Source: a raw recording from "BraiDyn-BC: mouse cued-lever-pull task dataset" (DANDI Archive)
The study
25 mice were trained over 15 sessions to pull a lever after a tone for water while the dorsal cortex was imaged; they were also imaged at rest and, after training, under anaesthesia with sensory stimulation. The collection was made to relate cortex-wide activity to movement and learning.

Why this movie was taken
It is an awake resting recording after training day 1, in a satiated, head-fixed male VGluT1-Cre::Ai162 mouse (VG1-GC#61, 109 days). No tones or rewards; the lever is free. GCaMP6s in excitatory neurons reports population calcium, imaged through intact skull. Olfactory bulbs top, visual cortex bottom, left hemisphere left. Left panel: blue-excited fluorescence, fixed contrast. Right panel: blue minus violet dF/F (reduces blood-flow signals; some remain on vessels), against each pixel's 25th percentile in this clip, -3.4% (black) to +26.2% (white). The clip is a 59.4 s excerpt; each frame averages 9 raw frames (about 0.3 s), blurring faster events. Scale not recorded. Lever pulls: 1.1-1.3, 3.2, 10.1, 10.9, 12.1, 14.1, 16.0, 20.4, 31.1-31.3, 33.7, 43.8, 44.4, 46.5 s; no licks. Load-sensor body movement was highest around 0-4, 10-18, 20-22, 30-36 and 44-46 s.

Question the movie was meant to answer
How does activity across the dorsal cortex vary at rest, and does it relate to spontaneous movement?

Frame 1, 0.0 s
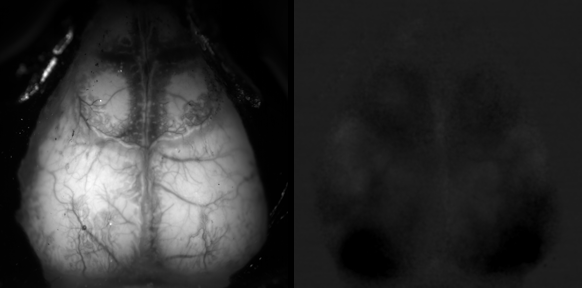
The excitatory neurons of the mouse dorsal cortex are being filmed through intact skull, from frontal motor areas through limb and whisker somatosensory cortex to retrosplenial cortex at the midline and visual cortex at the back. When these neurons fire, calcium enters and GCaMP6s brightens. Each point pools many cells and their processes, and the sensor's slow decay outlasts the spikes. Thalamic input, links between areas and callosal fibres usually make the two hemispheres co-vary, while arousal and movement can shift the whole sheet. With no tone or reward and a satiated animal, the recording asks how much of this activity is self-generated and how much accompanies spontaneous movement.

At the start, most of the cortex is quiet, lying close to its own low baseline, with frontal areas slightly below it. Both visual cortices are about 3% below baseline, at the floor of the display, a bilateral dip that suggests low population firing there, though imperfect blood-flow correction could deepen it. Lateral cortex, probably somatosensory, is only faintly raised on both sides. The load reading for this moment is an average over two seconds that also contains the 1.1 s pull, so it cannot show whether the animal is already moving. The raw fluorescence mainly shows anatomy, including surface vessels and skull sutures.

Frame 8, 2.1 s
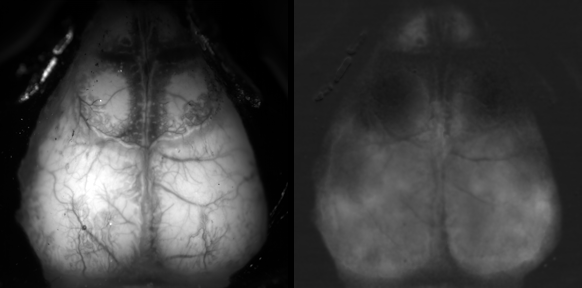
Excitatory neurons across the back two-thirds of both hemispheres become active together around the first lever pull, so movement now has a broad cortical counterpart. The visual dip was already shrinking by 0.6 s. Calcium then rises first in medial posterior cortex, probably retrosplenial, by about 3% at 0.9 s, at or just before pull onset, and limb somatosensory cortex follows at 1.2-1.5 s. By 2.1 s the rise includes visual cortex and is strongest posterolaterally (8-10%), probably near the whisker-auditory border. Anterolateral frontal cortex stays at baseline, so the response is widespread but not uniform.

The bilateral spread, outlasting the pull, fits arousal plus movement-related and sensory feedback better than a forelimb command alone. Retrosplenial activity this early could reflect preparation or arousal, but the 0.3 s averaging leaves little margin for saying that it led the pull. The midline flash at 1.2 s, gone by 1.8 s, follows the sagittal sinus and is probably blood or brain motion; the wider rise keeps growing after the flash has gone, so it is a separate and probably neuronal signal. The olfactory bulbs brighten too, perhaps with sniffing.

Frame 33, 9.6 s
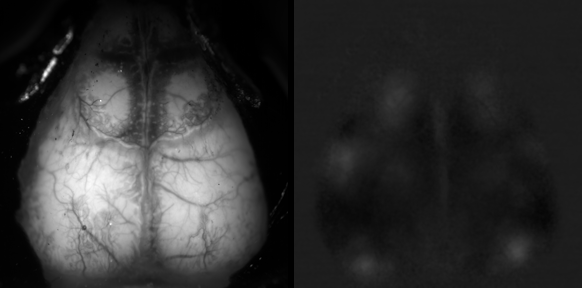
The excitatory population reaches one of its largest responses, then hands activity from the back of the cortex to the front as the body stills, and finally falls back to small local bursts. Posterolateral visual cortex climbs to about 22% on the left and 25% on the right by 3.0 s, so most of this surge precedes the 3.2 s pull and belongs to the wider movement or arousal around it. Limb cortex peaks later, at about 14% near 3.6 s, and anterolateral frontal cortex stays at baseline. The visual signal takes about a second to halve, as declining firing plus slow GCaMP6s decay would produce.

Once movement subsides, anterolateral frontal cortex, probably premotor, becomes the most active area on both sides from 4.8 s, reaching 7-8% at 6.3 s and returning to baseline by about 7 s. Lateral, probably whisker or mouth, somatosensory cortex dips to about -3% by 7.2 s on both sides; reduced drive or residual blood signal could contribute.

Paired visual patches grow from about 8.1 s, reaching 8% on the right at 8.4 s, alongside weaker frontal pairs. Both persist at 9.6 s, when only left lateral somatosensory cortex stays raised. Such pairing suggests callosal or shared thalamic drive, apparently self-generated, though eye and whisker movements are unmeasured and the next pull is only 0.5 s away.

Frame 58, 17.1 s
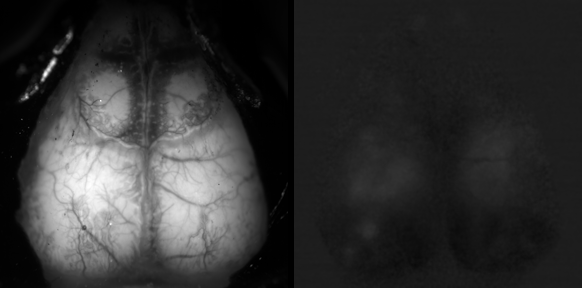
Renewed movement switches the excitatory network from local paired bursts into a repeated, pull-by-pull activation of body-related cortex. After each pull (10.1, 12.1, 14.1 and 16.0 s, with 10.9 s adding to the first) probable limb and trunk somatosensory cortex rises on both sides within about 0.3-0.6 s, then decays before the next. At 10.8 s medial frontal motor and posterolateral cortex join. A sagittal sinus flash, probably blood or brain motion, comes first or alongside, clearly at 10.2 and 14.1 s, but the limb signal peaks as the flash fades, which favours neuronal calcium and returning touch and postural feedback.

The peaks shrink through the bout, from about 11% to 7, 7 and 5%, while the load sensor also falls, so weaker movement, waning arousal or sensory adaptation could each explain it. By 12.0 s frontal and lateral, probably mouth, areas lie at or below baseline while limb cortex stays active, and a posterolateral band, probably whisker-auditory, accompanies it at 13.2 s.

Visual cortex, strongly active in the first bout, is largely spared here and lies below baseline by 15.6 s, so movement does not evoke one fixed pattern. Only weak limb-parietal activity remains at 17.1 s, about a second after the last pull.

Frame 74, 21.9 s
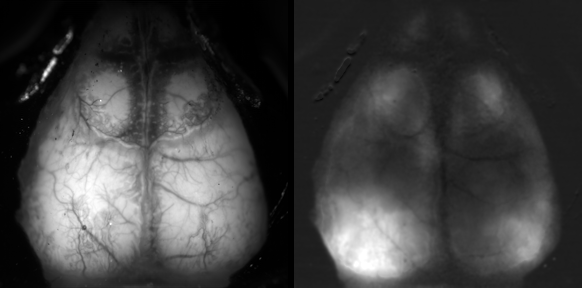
The excitatory network moves from small paired bursts to a strong left-sided visual surge, in a body-to-visual and frontal sequence around the 20.4 s pull. As movement eases, weak frontal pairs appear at 18.0 s, then visual patches that are clearly stronger on the right by 18.9-19.5 s. At the pull itself, the main new signal is the sagittal sinus flash, again probably blood or brain motion. By 20.7-21.0 s probable limb and trunk somatosensory cortex rises to about 7% on both sides, as after each earlier pull, consistent with sensory feedback or delayed GCaMP6s reporting.

Within another 0.9 s that activity falls, while left posterolateral visual cortex, already climbing, surges to about 23%, with its right partner near 13% and anterolateral frontal cortex near 8% on both sides. The image shifts by less than a tenth of a pixel, enough to outline the sharp-edged head hardware but far too little to create smooth regional signals, and raw fluorescence rises almost as much. Arousal may amplify visual and frontal populations together; an eye movement or lateralised visual input could explain the asymmetry, though neither is measured. The reversal of side argues against a fixed optical bias. Frontal cortex, low in the first bout, can therefore join movement-linked states.

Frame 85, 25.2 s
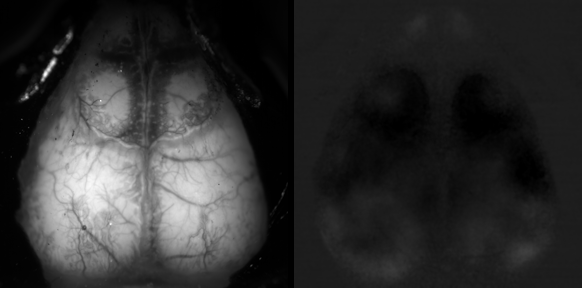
With body movement subsiding and no lever pull, the excitatory network keeps reorganising itself in brief bilateral bursts. The left visual surge falls from 23% to 3% within 0.6 s. Anterolateral frontal cortex dips with it, then surges on its own to about 11% on both sides at 22.8 s, when visual cortex is at baseline and the somatosensory cortex behind it partly below. Frontal populations therefore peak after visual ones, perhaps through visual-to-frontal links, shared drive or premotor circuits.

Visual patches appear at 23.4 s, stronger on the right. Activity then builds across the sheet: by 24.3 s both visual cortices reach about 14% and both frontal areas 12-13%, with limb cortex raised only to 5-6%. Raw fluorescence rises similarly, so this is mainly calcium. A brief arousal shift could recruit everything without a pull, but pupil and whisking are unmeasured. The burst is weaker and more even at 24.6 s, and by 25.2 s most cortex is near or below baseline, lowest in medial frontal and right lateral, probably somatosensory, areas; only a faint right visual patch remains.

These falls are fast for GCaMP6s, but raw fluorescence falls just as fast, so the blood correction did not create them.

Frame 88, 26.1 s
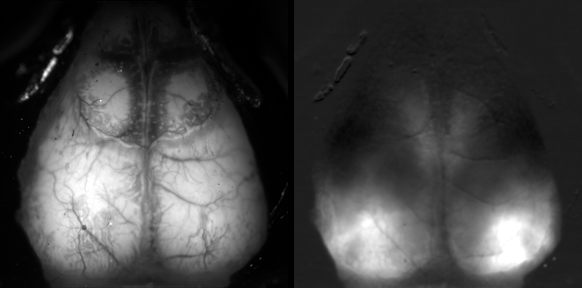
Excitatory neurons swing from low activity in the front half of the cortex to a powerful bilateral visual surge, with no lever pull. By 25.5 s the frontal and lateral somatosensory dips deepen and merge on both sides, suggesting a shared lull in drive, though residual blood signal could contribute. Medial areas recover first. A patch grows in right posterolateral visual cortex at 25.8 s, with a fainter left partner; within another 0.3 s both visual cortices surge to over 22%, the right only slightly stronger at its peak. Medial frontal cortex joins weakly, while lateral, probably mouth or whisker, cortex stays near baseline.

So steep a rise suggests near-synchronous firing, perhaps from arousal or an eye movement, neither measured. Outlines of vessels and head hardware reveal an image shift, as at 21.9 s, but it is only about a tenth of a pixel, too small to produce a smooth signal of this size. Raw fluorescence climbs almost as much as the corrected signal, so neuronal calcium is the main source. Strong visual activation therefore does not require a pull or a major movement bout.

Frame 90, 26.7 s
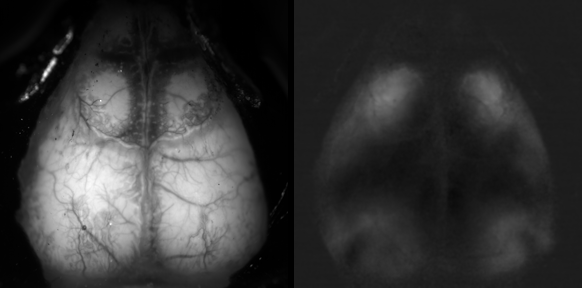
Excitatory activity shifts from the back of the cortex to the front, again without a lever pull. Both visual cortices lose about half their signal by 26.4 s, when frontal cortex is only faintly raised. By 26.7 s anterolateral frontal cortex, probably premotor, is the most active area on both sides at 8-9% and visual cortex keeps only a weak remnant. Lateral somatosensory cortex recovers slightly, while medial limb-trunk cortex falls below baseline.

A frontal peak also followed the visual surge of 21.9 s, by 0.9 s, so this order may be a recurring network pattern. Visual-to-frontal links, a shared thalamic or arousal drive, or preparation of an unmeasured face or eye movement could each produce it; the order alone does not show that one area drove the other.

The outlines of the head hardware fade as the frontal pair strengthens, so motion is a poor explanation for it. The visual signal halves in about 0.3 s, fast for GCaMP6s, yet raw fluorescence drops equally quickly; firing probably stopped abruptly, and signal from fine processes may clear faster than that from cell bodies.

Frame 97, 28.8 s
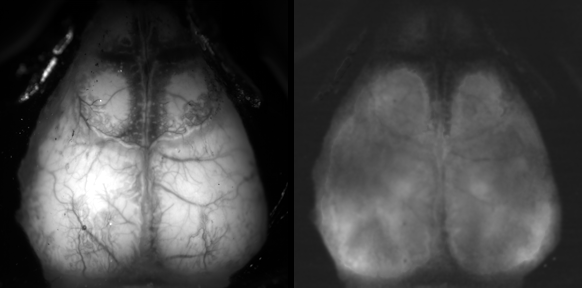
The excitatory network swings from a near cortex-wide lull to broad bilateral activation, still with no lever pull. Frontal activity collapses by 27.0 s and most areas fall below baseline. A left posterolateral visual patch then appears at 27.3 s with a weaker right partner; it dims but persists until 28.2 s, so local firing survives the lull.

By 28.5 s both posterolateral visual areas surge, left stronger, as the whole sheet rises by about 7%. Within 0.3 s central visual cortex weakens while frontal cortex gains slightly, to 8-9%, and paired spots emerge in medial parietal or trunk somatosensory cortex. Frontal cortex rises with the sheet, so the long visual-to-frontal delay seen earlier is not obligatory.

An arousal shift could recruit all these areas at once. Vessel and head-hardware outlines mark a shift of about a twentieth of a pixel, too small to lift the whole sheet. Raw fluorescence rises by nearly the same amount in visual, frontal and limb cortex, and blood-flow changes that moved both excitation channels would mostly cancel, so the shared rise is largely neuronal calcium too.

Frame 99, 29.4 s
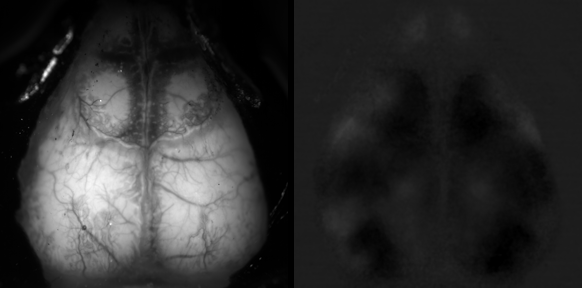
The excitatory network drops back from broad activation into a bilateral lull, with no pull and the body quiet. By 29.1 s the signal shared across the sheet has fallen to about a third. By 29.4 s medial frontal motor, lateral somatosensory (probably whisker) and central visual cortex lie below baseline in both hemispheres. The paired medial parietal or trunk spots fade but stay just above their surroundings, as do anterolateral, probably mouth-related, cortex and the left posterolateral rim.

Central visual cortex was already weaker than its lateral surroundings at 28.8 s, so a regional pattern survives while a common signal disappears. Firing probably falls as shared arousal or thalamic drive withdraws, with local input sustaining the spots. The collapse is fast for GCaMP6s decay, but raw fluorescence follows the same course, so it is not a product of the blood correction; residual blood signal may still deepen the dips slightly. The quick reversal suggests a brief burst rather than a lasting rise in arousal.

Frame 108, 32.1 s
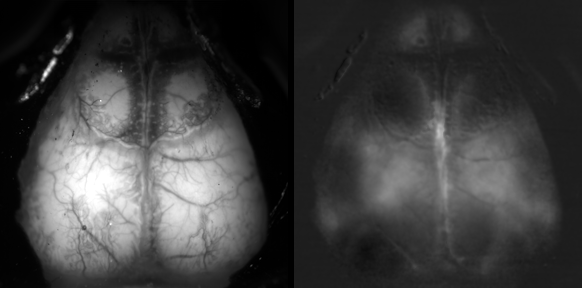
The excitatory network moves from a deepening lull into strong bilateral activation of body-related cortex around the 31.1 s pull. Until about 30.9 s frontal, lateral and visual areas stay 1-3% below baseline and the medial parietal spots fade. The load reading is high for 30-32 s, but that average includes the pull, and nothing in the image moves before it, so the lull probably precedes the movement rather than accompanying it. At 30.6 s a faint patch appears in left, probably forelimb, somatosensory cortex. In this study's task the lever is pulled with the right forelimb, so the patch lies opposite that paw; preparation or a small paw movement could drive it.

At the pull, the sagittal sinus flash dominates. By 31.5 s probable limb, trunk and neighbouring parietal cortex has risen to about 8% on both sides, and by 31.8 s a posterolateral, probably whisker-auditory, band joins. This activity stays high while the sinus flash weakens, so neuronal calcium is a better explanation than motion alone. Delayed sensory feedback and slow GCaMP6s reporting fit the lag.

By 32.1 s the flash returns without a pull, marking renewed blood or brain motion. Left visual and anterolateral frontal cortex stay low, repeating the body-weighted pattern of the second bout.

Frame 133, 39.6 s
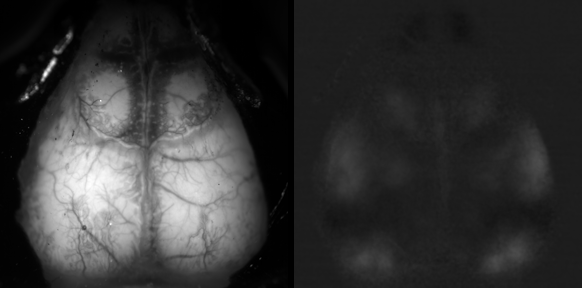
The excitatory network moves from body-related to visual activation during the third movement bout, then returns to small paired bursts once the body is still. At 33.3 s probable limb, trunk and parietal cortex is stronger on both sides (12-14%) although the sinus flash has gone, which supports neuronal calcium. With the 33.7 s pull visual cortex surges, reaching about 20% across the left at 34.2 s and 13% posterolaterally on the right, while anterolateral frontal cortex stays at baseline. Arousal, eye movement or self-motion could recruit it. This resembles the body-to-visual order around 20.4 s, so the third bout does not simply repeat the second.

The surge halves in about a second, is much weaker by 36.0 s and near baseline by 37.2 s, a decline that GCaMP6s decay could largely account for.

Visual patches return from 37.5 s, left stronger at first. By 39.6 s lateral, probably whisker or mouth, somatosensory cortex and weak frontal areas are active as bilateral pairs. Left lateral cortex was low during the bout, so rest engages a different network, as it did near 9.6 s.

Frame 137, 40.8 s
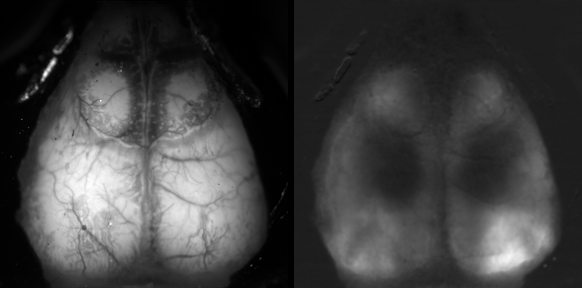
The resting excitatory network escalates from small paired bursts into a visual-to-frontal surge, with no lever pull and outside the main movement bouts. The weak frontal pair fades by 40.2 s, but the lateral somatosensory pair holds at about 3% while right visual cortex strengthens and spreads forward. By 40.5 s it surges to about 16%, its left partner joins at half that height, and the lateral and posterior sheet rises. By 40.8 s anterolateral frontal cortex, probably premotor, has joined on both sides at 6-7% while visual cortex stays high. Limb and trunk somatosensory cortex stays near baseline in both hemispheres, the reverse of the body-weighted bouts.

This is a third visual-to-frontal sequence, after 21.9 and 26.1 s, strengthening the case for a recurring pattern. Arousal, or an unmeasured eye or face movement, could drive it with little body feedback; the sustained lateral pair would suit whisking or mouth movement. Head-hardware outlines again mark a shift of less than a tenth of a pixel, too small to explain the rise, and raw fluorescence grows almost equally, favouring neuronal calcium.

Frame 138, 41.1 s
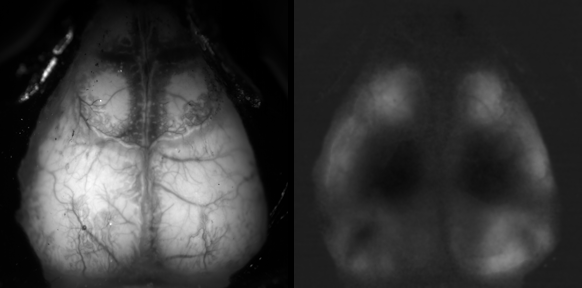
The excitatory network completes another shift from visual to frontal dominance, with no lever pull. Right visual cortex loses about 60% of its signal within 0.3 s and its left partner keeps only a weak remnant, while anterolateral frontal cortex, probably premotor, gains slightly to 8-9% on both sides. A lateral strip, probably mouth and whisker somatosensory cortex, also stays active in both hemispheres at about 7%. This pairing of frontal and orofacial areas would fit an unmeasured face or whisker movement, or its preparation, though shared arousal or thalamic drive remains possible.

Limb and trunk somatosensory cortex, already the low point of the surge, sinks to 1-2% below baseline bilaterally, and medial posterior cortex falls too. Drive to limb areas may be withdrawn, or a signal shared across the sheet may simply have ended; one movie cannot separate these. The visual fall is fast for GCaMP6s, but raw fluorescence falls equally fast, so the blood correction does not explain it. Frontal and lateral activity persists through it, which shows that the drop is regional rather than a change over the whole field.

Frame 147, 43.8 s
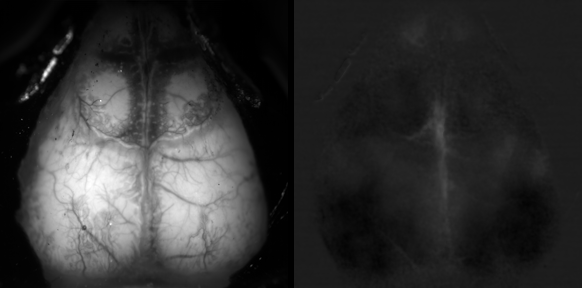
The excitatory network lets its visual-to-frontal surge run down into a posterior lull, then meets the 43.8 s pull with little cortical activation. Left visual cortex falls below baseline first, by 41.4 s; the right keeps a patch until 41.7 s and is silent by 42.3 s. The frontal and orofacial pairs last longer: by 42.0 s the lateral strip has shrunk to one patch per hemisphere, probably mouth or whisker somatosensory cortex, and the frontal pair fades until only a faint, mainly left, remnant is left at 43.2 s. A decline over 1-2 s suits falling firing plus GCaMP6s decay, which supports a neuronal origin for these pairs.

Posterolateral cortex sinks nearly 3% below baseline on both sides, while limb areas recover to near baseline, perhaps as drive is redistributed. The olfactory bulbs brighten weakly from 43.2 s, before the pull; sniffing or arousal could explain this, but neither is measured.

At the pull, the sagittal sinus and a side branch dominate, again probably blood or brain motion. Limb cortex shows no clear surge yet, as at 20.4 and 31.1 s, so any sensory response is still to come.

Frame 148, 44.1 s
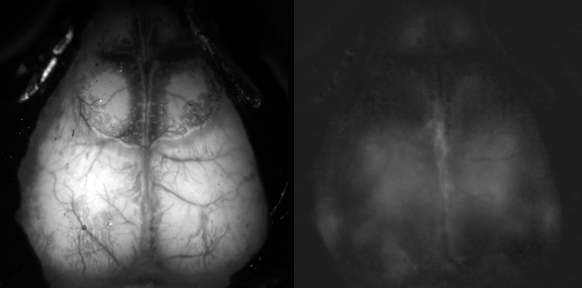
The excitatory network now produces the body-related response that was missing at the pull. Within about 0.3 s of the 43.8 s pull, probable limb and trunk somatosensory cortex and neighbouring parietal cortex rise together by about 6% on both sides, while anterolateral frontal cortex stays low. Most earlier pulls made from a quiet limb cortex were followed by the same sequence (10.1, 14.1, 16.0, 20.4 and 31.1 s), which fits returning touch and postural feedback delayed slightly by GCaMP6s. Whole-body movement or arousal would explain why both hemispheres respond, and preparation for the 44.4 s pull could contribute.

Small patches also appear at both posterolateral rims, probably auditory or whisker-related cortex; lever noise or whisking could drive them, but neither is measured. Much of the posterior lull lifts, though central visual cortex stays low, especially on the right.

The sinus stays bright while its side branch fades, so blood or brain motion persists. However, the paired areas are broad and smooth, and vessels cross the right one as dark lines, which favours calcium in the tissue.

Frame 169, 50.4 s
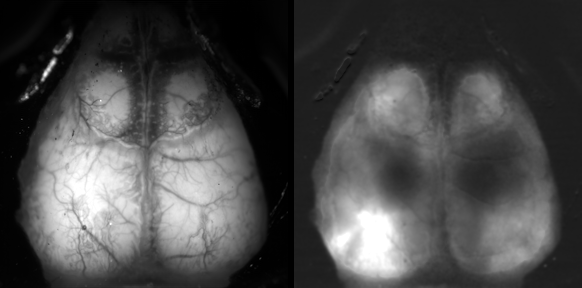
The excitatory network finishes its body-related response, then swings into its strongest combined visual-frontal surge so far, outside the main movement bouts and with no pull. At 45.0 s, after the 44.4 s pull, limb-trunk cortex reaches 12-15%, with parietal and posterolateral cortex, although the sinus flash has faded, supporting neuronal calcium. It is declining by 46.2 s. The 46.5 s pull brings neither a sinus flash nor a new body-related rise by 47.4 s, only a right visual patch, so a lever deflection alone is not enough; whole-body movement may matter more.

Anterolateral frontal cortex rises from 47.4 s, reaches 7-8% with paired visual patches at 48.3 s and is still clearly active at 49.2 s. Left visual cortex grows by 50.1 s; at 50.4 s it saturates the display, its right partner and both frontal areas (11-16%) join, and limb-trunk cortex stays near baseline. Frontal activity here precedes the surge, favouring shared drive, perhaps arousal or eye movement, over simple visual-to-frontal spread. The outlines mark a shift of less than a tenth of a pixel, which cannot explain the regional, lopsided pattern or its height, and raw fluorescence rises just as much.

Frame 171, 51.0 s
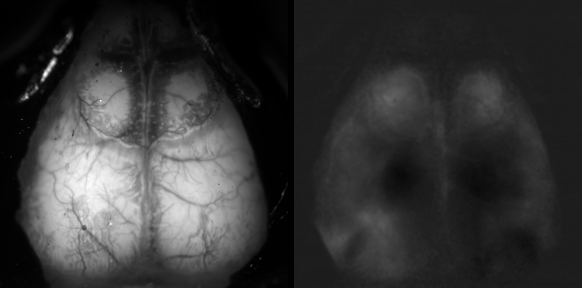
The excitatory network collapses from its visual-frontal surge into a weaker frontal-dominant state, with no pull and outside the main movement bouts. Left visual cortex, which saturated the display, halves by 50.7 s and keeps only a dim remnant at 51.0 s. Its right partner falls to baseline, with a posterolateral patch below it. Anterolateral frontal cortex, probably premotor, dims as well but is now slightly the most active area on both sides, at 5-6%. Frontal activity outlasted visual activity after 21.9, 26.1 and 40.8 s too, so the recurring feature seems to be frontal persistence, perhaps through local recurrence or longer-lasting shared drive.

Limb-trunk cortex sinks below baseline in both hemispheres. It was already the low point of the surge, so the end of a drive shared across the sheet could explain this as well as new inhibition. The hardware outlines fade simultaneously and the visual signal halves in about a third of a second, fast for GCaMP6s. Raw fluorescence follows the same course, so neither the tiny image shift nor the blood correction accounts for it; firing probably ended abruptly.

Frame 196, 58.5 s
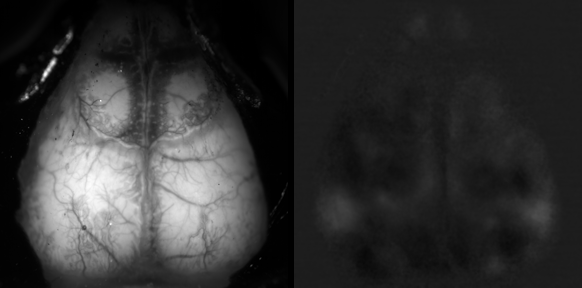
With no pull, the excitatory network produces a run of separate frontal, visual and body-related bursts, then settles into small bilateral patches. Anterolateral frontal cortex, probably premotor, bursts alone at 52.2 s (11-12%, both sides) and is back at baseline by 53.1 s. Visual cortex then surges, left stronger, to 19% and 14% at 53.4 s, and frontal cortex follows with a second peak at 53.7 s. A weaker repeat has visual cortex at 54.6 s and frontal cortex at 54.9 s. The visual-to-frontal order therefore returns twice, although frontal cortex can also fire without a visual partner. Shared arousal drive or reciprocal links could allow both.

From 56.1 s visual activity returns, stronger on the right. After a brief sinus flash at 56.4 s, limb-trunk cortex rises to 6-8% on both sides at 56.7 s and right posterolateral cortex to 11%, while the load sensor is above average. This matches the response to earlier pulls, so body movement without the lever probably suffices. It is gone by 57.6 s. Paired posterolateral patches, probably auditory or whisker-related, brighten at 57.9-58.2 s and remain at 58.5 s, when most other cortex is near or below baseline.

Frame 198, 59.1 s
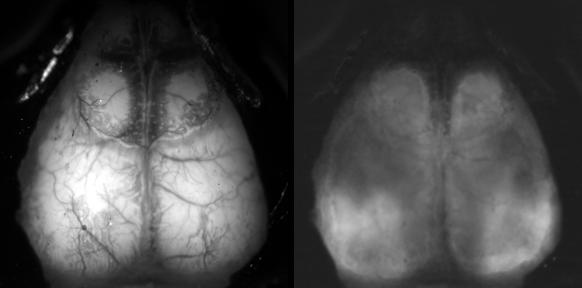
The excitatory network leaves its lull for a bilateral posterior-frontal surge, with no lever pull and outside the main movement bouts, so the quiet at 58.5 s was a pause rather than a settled state. By 58.8 s the paired posterolateral patches have expanded into lateral visual cortex, medially on the left and along the posterior rim on the right. Frontal cortex rises in the same 0.3 s on both sides, which favours shared arousal or thalamic drive over slow spread from back to front.

By 59.1 s the whole sheet has risen: posterolateral cortex to about 14-15%, visual cortex to 13%, and frontal and limb-trunk cortex to 6-9%. Lateral, probably whisker or mouth, somatosensory cortex remains lowest and limb-trunk cortex forms no peak of its own. Faint vessel and hardware outlines mark a shift of only a few hundredths of a pixel, and raw fluorescence rises by the same amount in each region, so the shared rise is mainly neuronal calcium. The olfactory bulbs hardly change, so the signal is not simply field-wide. Its cause remains unclear because eye movement, whisking and pupil were not measured.

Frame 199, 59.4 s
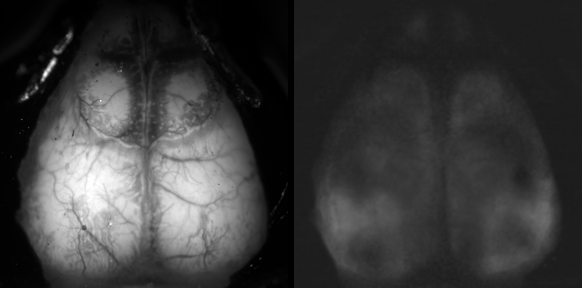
The excitatory network loses most of the surge within 0.3 s and falls back to its posterolateral core, still with no pull. Paired patches in lateral visual and neighbouring, probably auditory or whisker, cortex remain the most active tissue at about 7%, while central left visual cortex and right lateral somatosensory cortex fall lowest. Frontal cortex keeps only a faint bilateral remnant of 2-3%, so neither frontal persistence nor a visual-to-frontal delay appears here.

A loss this fast and widespread is quick for GCaMP6s decay, and the faint vessel and hardware outlines disappear with it. Raw fluorescence falls in step, however, and the image shift was far too small to matter, so the drive shared by these areas probably ended abruptly. The surviving patches were present before the surge, which supports locally sustained firing or continued thalamic drive rather than movement feedback.

